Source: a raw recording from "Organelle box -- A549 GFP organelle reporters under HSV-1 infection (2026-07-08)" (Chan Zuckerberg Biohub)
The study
Live A549 human lung adenocarcinoma cells, each well carrying one GFP-tagged organelle marker, are left uninfected or given mCherry-tagged herpes simplex virus 1 (HSV-1) at MOI 3 and imaged on a spinning-disk confocal.

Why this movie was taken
It is one of 32 infected fields (wells B2, C2) with this marker; 18 uninfected fields (A2, D2) are the control. The archive collects organelle, phase, virus and nuclear images over time; nobody chose this field for what it shows. Four panels show one field: top left, GFP-TOMM20 (mitochondrial outer membrane), a maximum projection that may not span the whole cell depth; top right, label-free phase reconstructed from brightfield, one plane; bottom left, viral mCherry, which fills infected cells, one plane; bottom right, Hoechst (DNA), one plane. There are 7 frames, at 0, 3, 6, 9, 12, 15 and 18 h after virus was added; 0.351 µm per pixel. Fluorescence is shown at gamma 0.7 with fixed contrast, and the brightest parts can saturate. Bleaching, drift and focus are uncorrected. Cells can move, divide or detach unseen between frames. Fields of one well may overlap and are not independent replicates.

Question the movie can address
Do the mitochondrial marker, cell shape, viral mCherry and nuclear DNA stain change over 18 h after virus is added, and if so when and in which cells?

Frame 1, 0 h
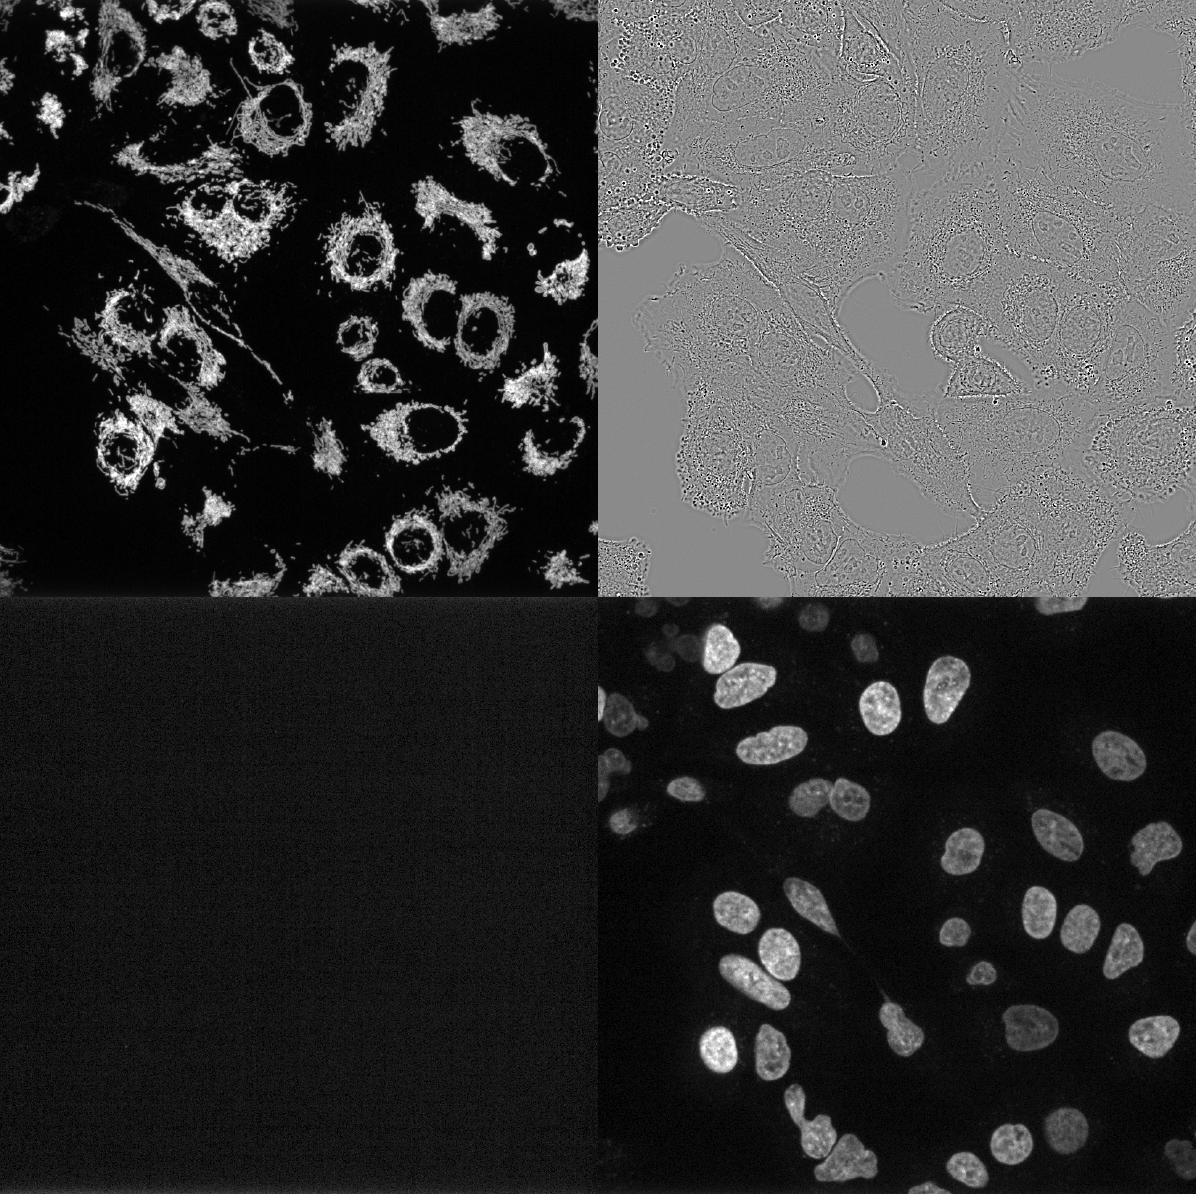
These A549 cells are a spread epithelial sheet with gaps, each powered by mitochondria whose outer membrane carries GFP-TOMM20, a receptor of the protein-import complex. Mitochondria normally fuse, divide and travel along microtubules, so their layout reports both their own state and that of the cytoskeleton. HSV-1 delivers its genome to the nucleus, where viral transcription and DNA replication take place. The experiment asks how mitochondria, cell shape and host DNA respond as viral mCherry accumulates.

At 0 h the virus has only just been added, and no cell shows mCherry above background. That means no detectable viral reporter expression; incoming particles could be present unseen. Mitochondria form dense tubular networks around the nuclei, with threads reaching outward and, in one spindle-shaped cell, running along its long processes. Most cells lie flat, and most nuclei are smooth ovals with textured chromatin and dark patches, probably nucleoli.

The starting population is not uniform. One cell appears binucleate, and a fine DNA thread joins two other nuclei, probably a chromatin bridge from faulty division. Two small neighbours may be recent daughters, and a crowded, granular cluster contains small, lobed or out-of-focus nuclei. These irregularities predate any visible infection, so they should not later be credited to the virus.

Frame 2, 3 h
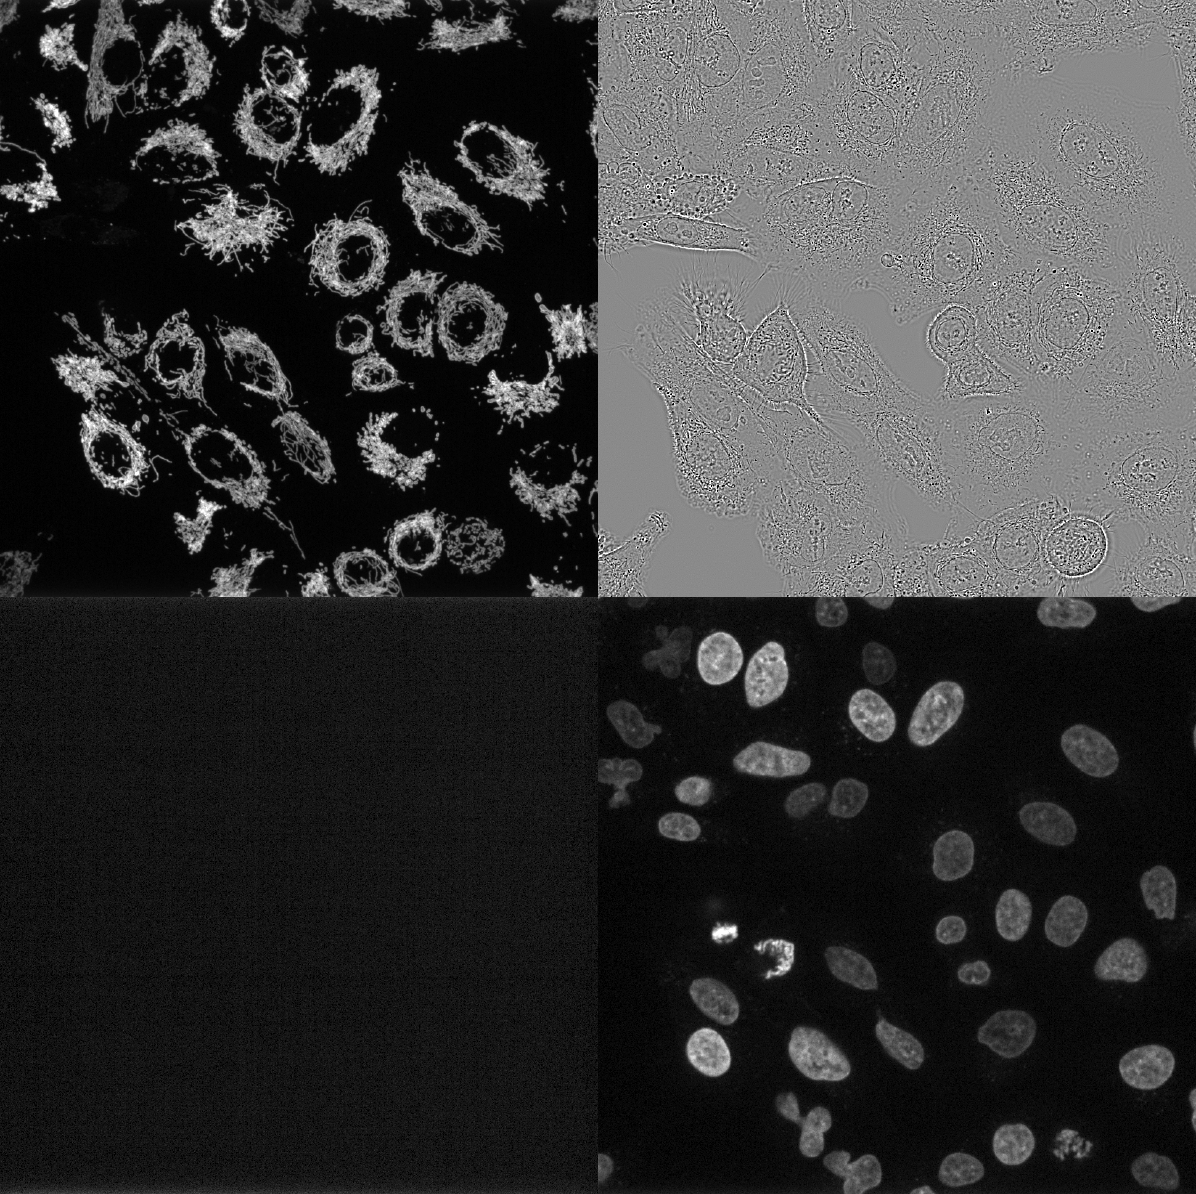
By 3 h the cells are still moving and at least one is dividing, with no detectable viral mCherry. In Vero cells given a similar dose, most HSV-1 reporter onsets fell between about 2 and 5 h (PMC5671993), so infection may have begun below detection.

Near the lower edge, a flat cell has rounded up: its chromatin is condensed into separate clumps and its mitochondria are scattered as short pieces, fitting prometaphase. Fission at mitosis normally helps share mitochondria between daughters. Two neighbours on the left also hold compact, bright DNA, but both remain angular and one keeps a tubular network, so division or abnormal condensation is possible.

In many other cells mitochondria now form longer, clearer threads, and connected stretches of network have lengthened by roughly a quarter. Image sharpness has not changed, so focus is an unlikely cause. Three uninfected fields show no consistent lengthening over the same interval, which fits an early response to virus, as in mouse fibroblasts whose mitochondria elongate from 4 h (PMC11045090); handling during inoculation could also contribute. The spindle-shaped cell has retracted into a compact oval. The DNA thread is no longer visible, and one nucleus keeps a pointed tip, suggesting the bridge broke or left the focal plane.

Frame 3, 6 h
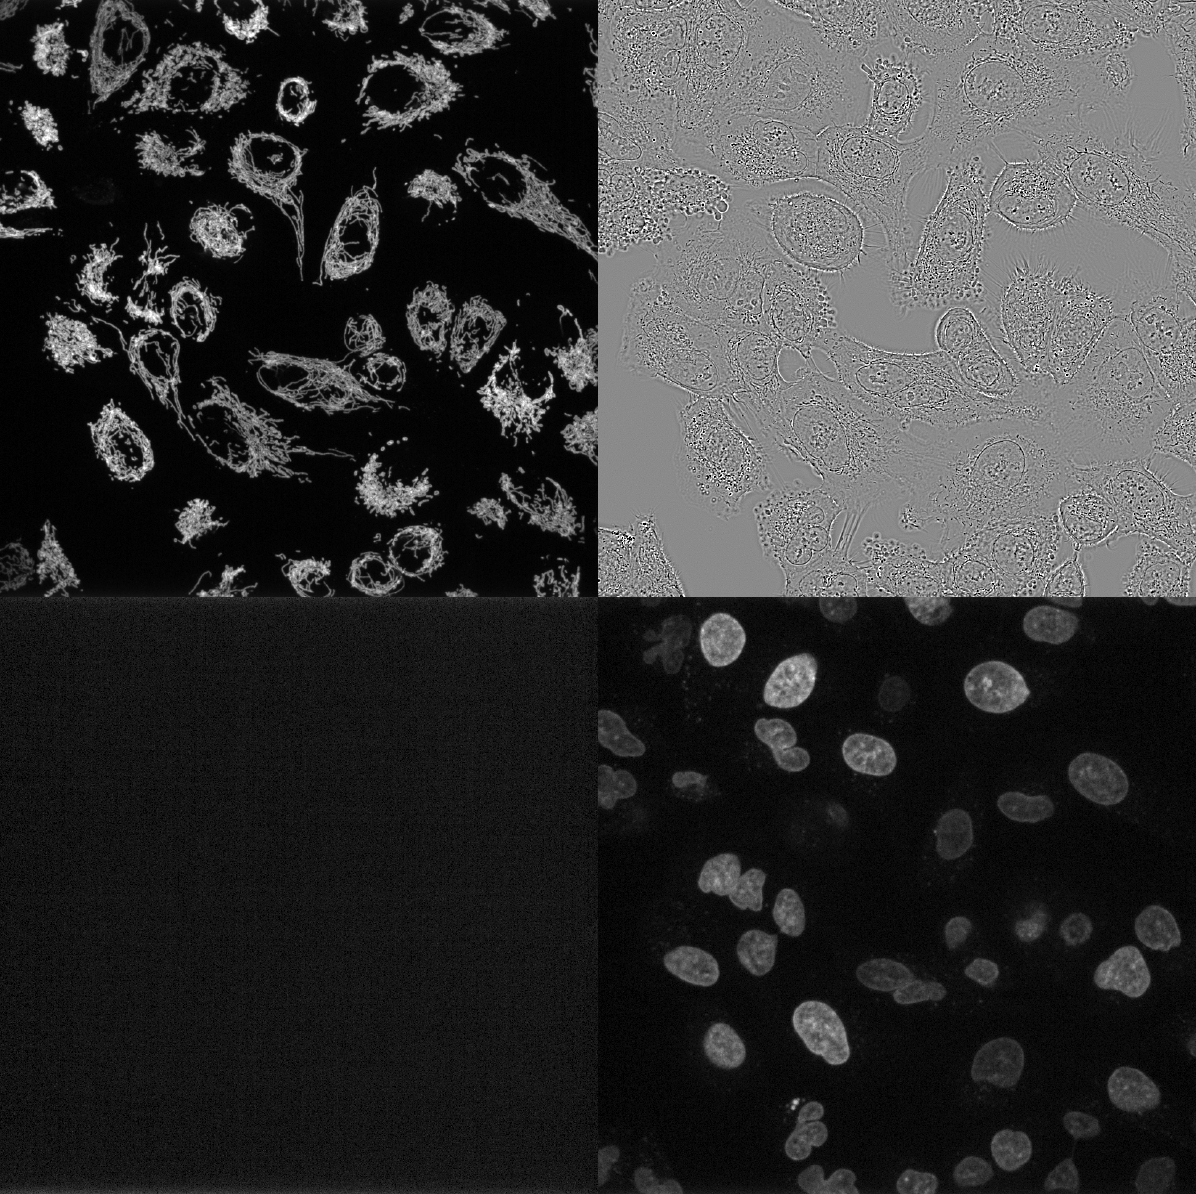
By 6 h the cells are completing divisions and reorganising their shape, still without detectable viral mCherry. The lower-edge prometaphase cell is gone, and two smaller nuclei lie there, joined by a fine DNA thread. They are probably its daughters, their chromatin incompletely separated. On the left, the two compact DNA masses have given way to four decondensed nuclei, some lobed or touching. This favours mitosis over abnormal condensation for those cells, although the separations themselves were missed.

Several interphase cells have pulled in their margins. Some are now compact with sharp borders, others show fine retraction fibres or small surface blebs, and some of their nuclei look faint or blurred, probably lifted out of the focal plane. Long TOMM20-labelled threads run into the tapering tails, suggesting microtubule tracks persist, and there is no general mitochondrial fragmentation; networks are at least as connected as at 3 h.

The sheet as a whole has barely changed the area it covers since 0 h, whereas uninfected fields have gained ground and started closing their gaps. That contrast makes an early viral effect on spreading or adhesion plausible. Migration, pre-mitotic rounding or stress could still explain any one cell; without mCherry, infection cannot be assigned to particular cells.

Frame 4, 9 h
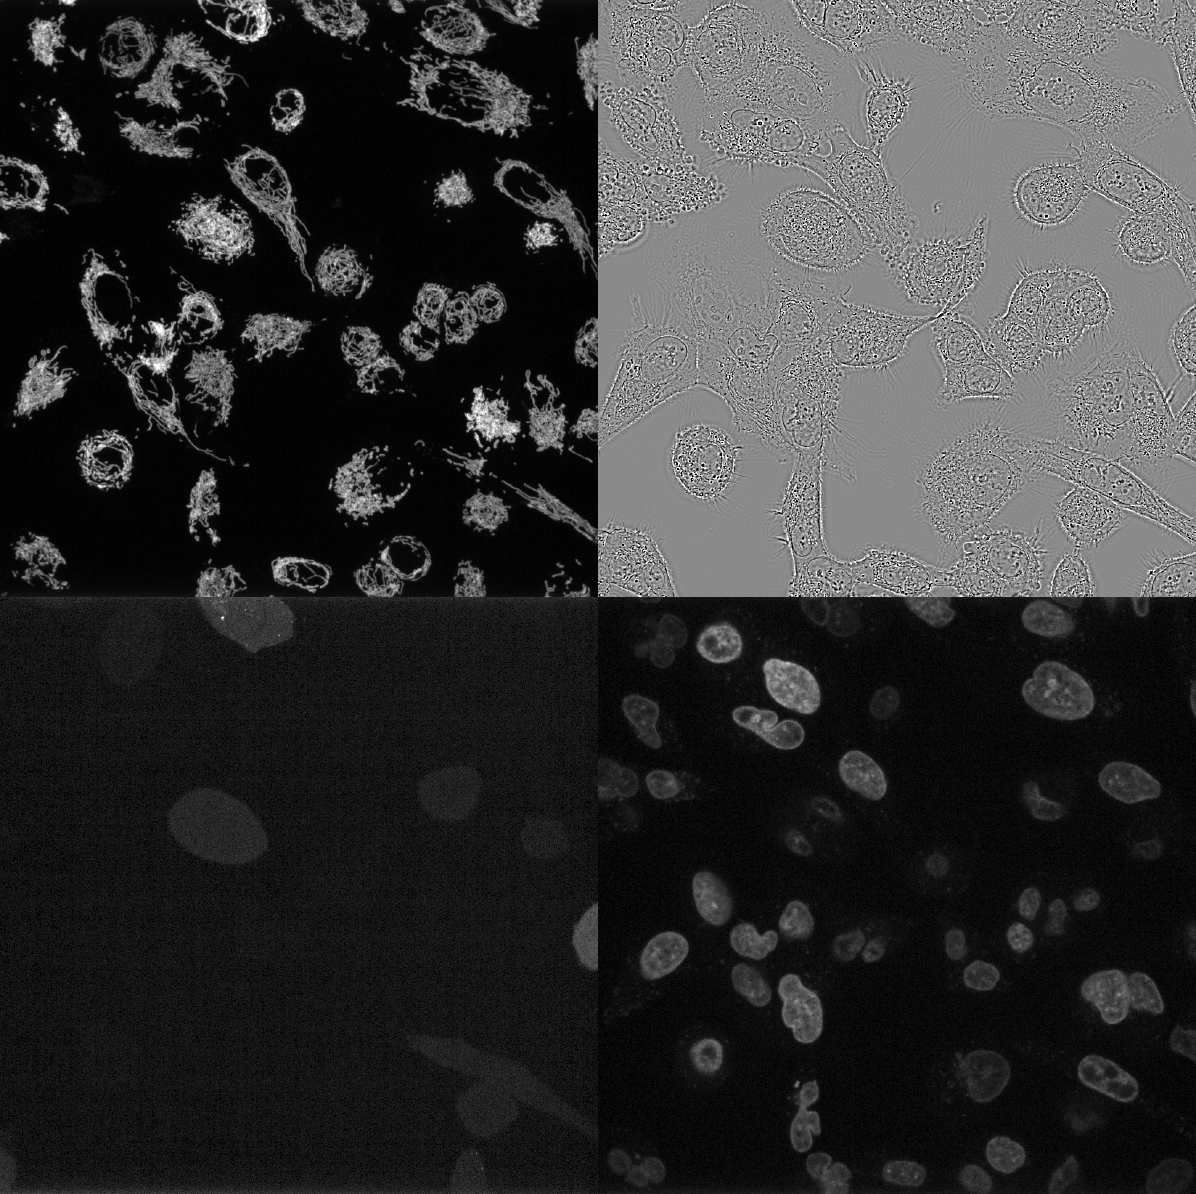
By 9 h HSV-1 gene expression has become detectable: a minority of cells, roughly one in five, now contain diffuse viral mCherry, above a background that was empty at 6 h. The signal is strongest in a cell cut by the right edge, next strongest, with small puncta, in one at the upper edge, and weak in most others. This staggered onset probably reflects differences in viral dose, entry and expression; mCherry-negative cells may still be infected.

The sheet is now retracting. Cells cover about 78% of the field, down from 88% at 6 h, while uninfected fields keep filling in, so contraction belongs to the virus-treated culture rather than to ordinary growth. Two mCherry-positive cells were already compact with sharp borders at 6 h, so their contraction preceded detectable reporter. Rounding does not identify expressing cells, though: a long spindle-shaped cell is positive, while a newly rounded cell on the left shows no mCherry.

Mitochondria likewise lack one infected pattern, forming dense masses in compact positive cells but long threads in the spindle cell. That cell's nucleus has dark areas within a DNA-rich rim, perhaps early viral replication compartments displacing chromatin, although nucleoli could contribute. Elsewhere, four small nuclei sit where two neighbouring cells lay, suggesting missed divisions or regrouping.

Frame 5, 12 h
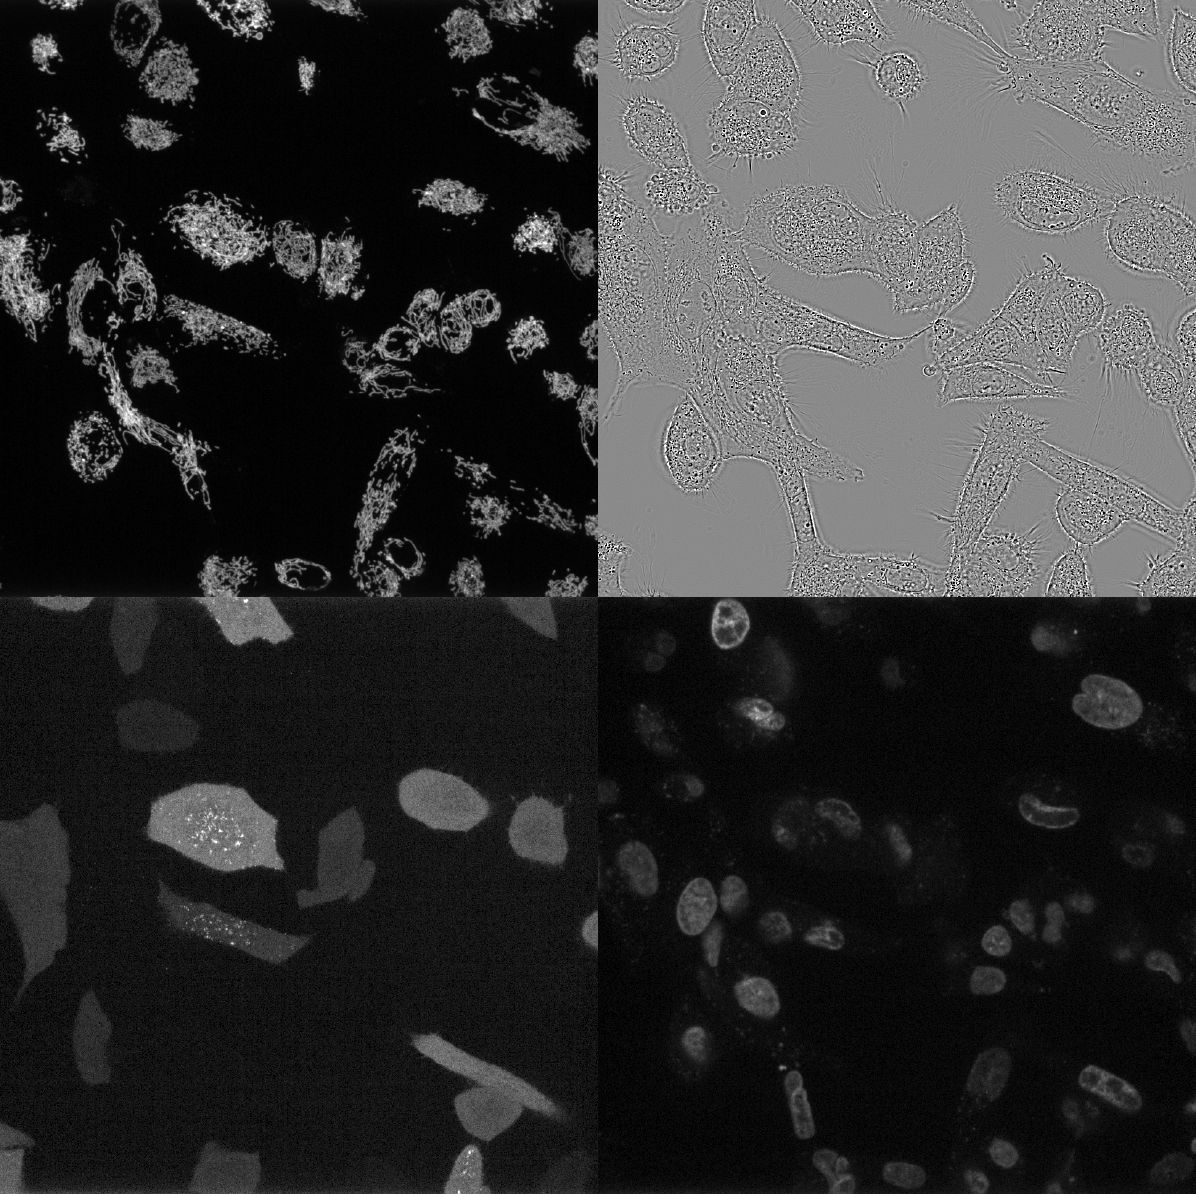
HSV-1 expression is now accelerating, with mCherry brighter in cells already positive at 9 h and newly detectable in others. The left-hand cell that rounded while mCherry-negative is now weakly positive, so there too contraction preceded detectable reporter. Rounding is not a fixed endpoint: the large compact central cell has spread into an angular shape as its signal rose. It and the elongated cell below contain clustered puncta, perhaps viral assemblies, largely near or over the nuclei.

Several positive cells now have nuclei with hollow interiors and DNA-rich rims, consistent with replication compartments pushing chromatin outward, though one similar nucleus lies in a narrow lower cell without clear mCherry.

Mitochondria have changed from threads to shorter pieces in the left-hand cell and the positive spindle cell, probably through increased fission or reduced fusion. A lower cell without clear mCherry is elongating and also has short pieces, but it has carried short, plump mitochondria since 0 h, so its fragmentation is its own starting state rather than a change at this stage. Other mCherry-negative cells keep long threads.

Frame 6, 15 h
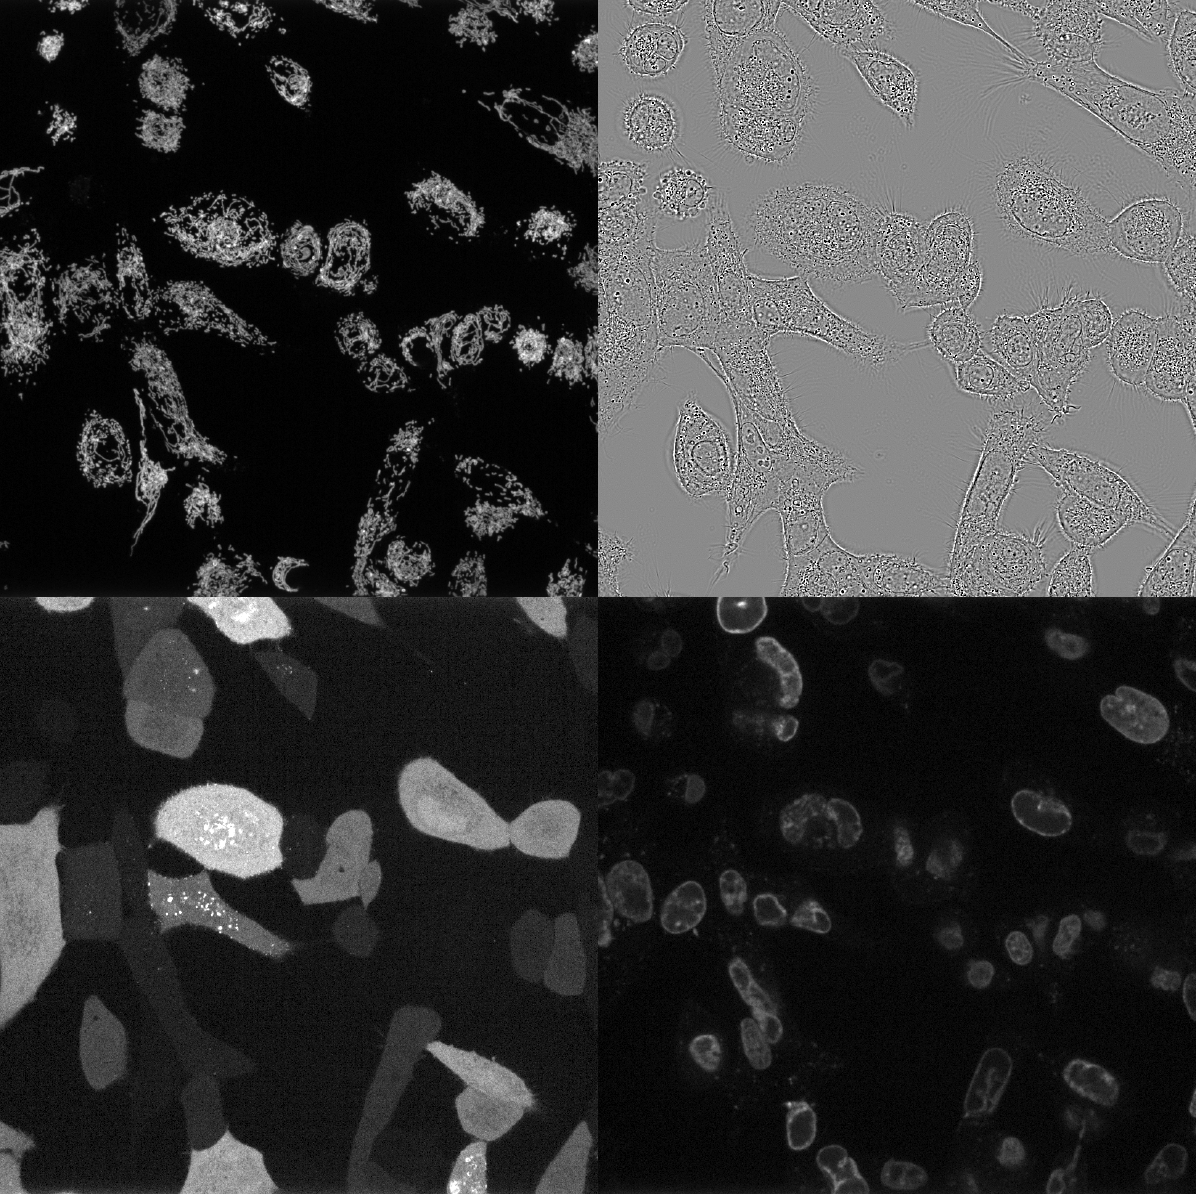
HSV-1 expression has now spread to most cells in the field. Cells already positive at 12 h are brighter, and many others, including an adjoining pair at the right, show weak mCherry. Late-starting cells could be slow primary infections or second-round ones; the frames cannot separate these. Puncta in the central and elongated cells are larger and brighter, perhaps growing viral assemblies or protein aggregates. In the stretching upper-right cell, mCherry is higher over the nucleus than around it.

More nuclei are now smooth ovals with DNA-rich rims and dim interiors, fitting expanding replication compartments that marginalise chromatin; rims are sharper in mCherry-positive nuclei than in negative ones. The long lower cell's nucleus went from textured to rimmed as mCherry appeared, although its mitochondria had been short from the start. The narrow cell whose nucleus was rimmed without mCherry at 12 h is now weakly positive, so chromatin displacement there probably preceded detectable reporter.

Mitochondria surround the nuclei of several cells and are mostly shorter than at 6 h, while a narrow spindle cell with barely detectable mCherry keeps long threads. Two upper-left cells are rounded with little or no mCherry, so rounding still does not track reporter level.

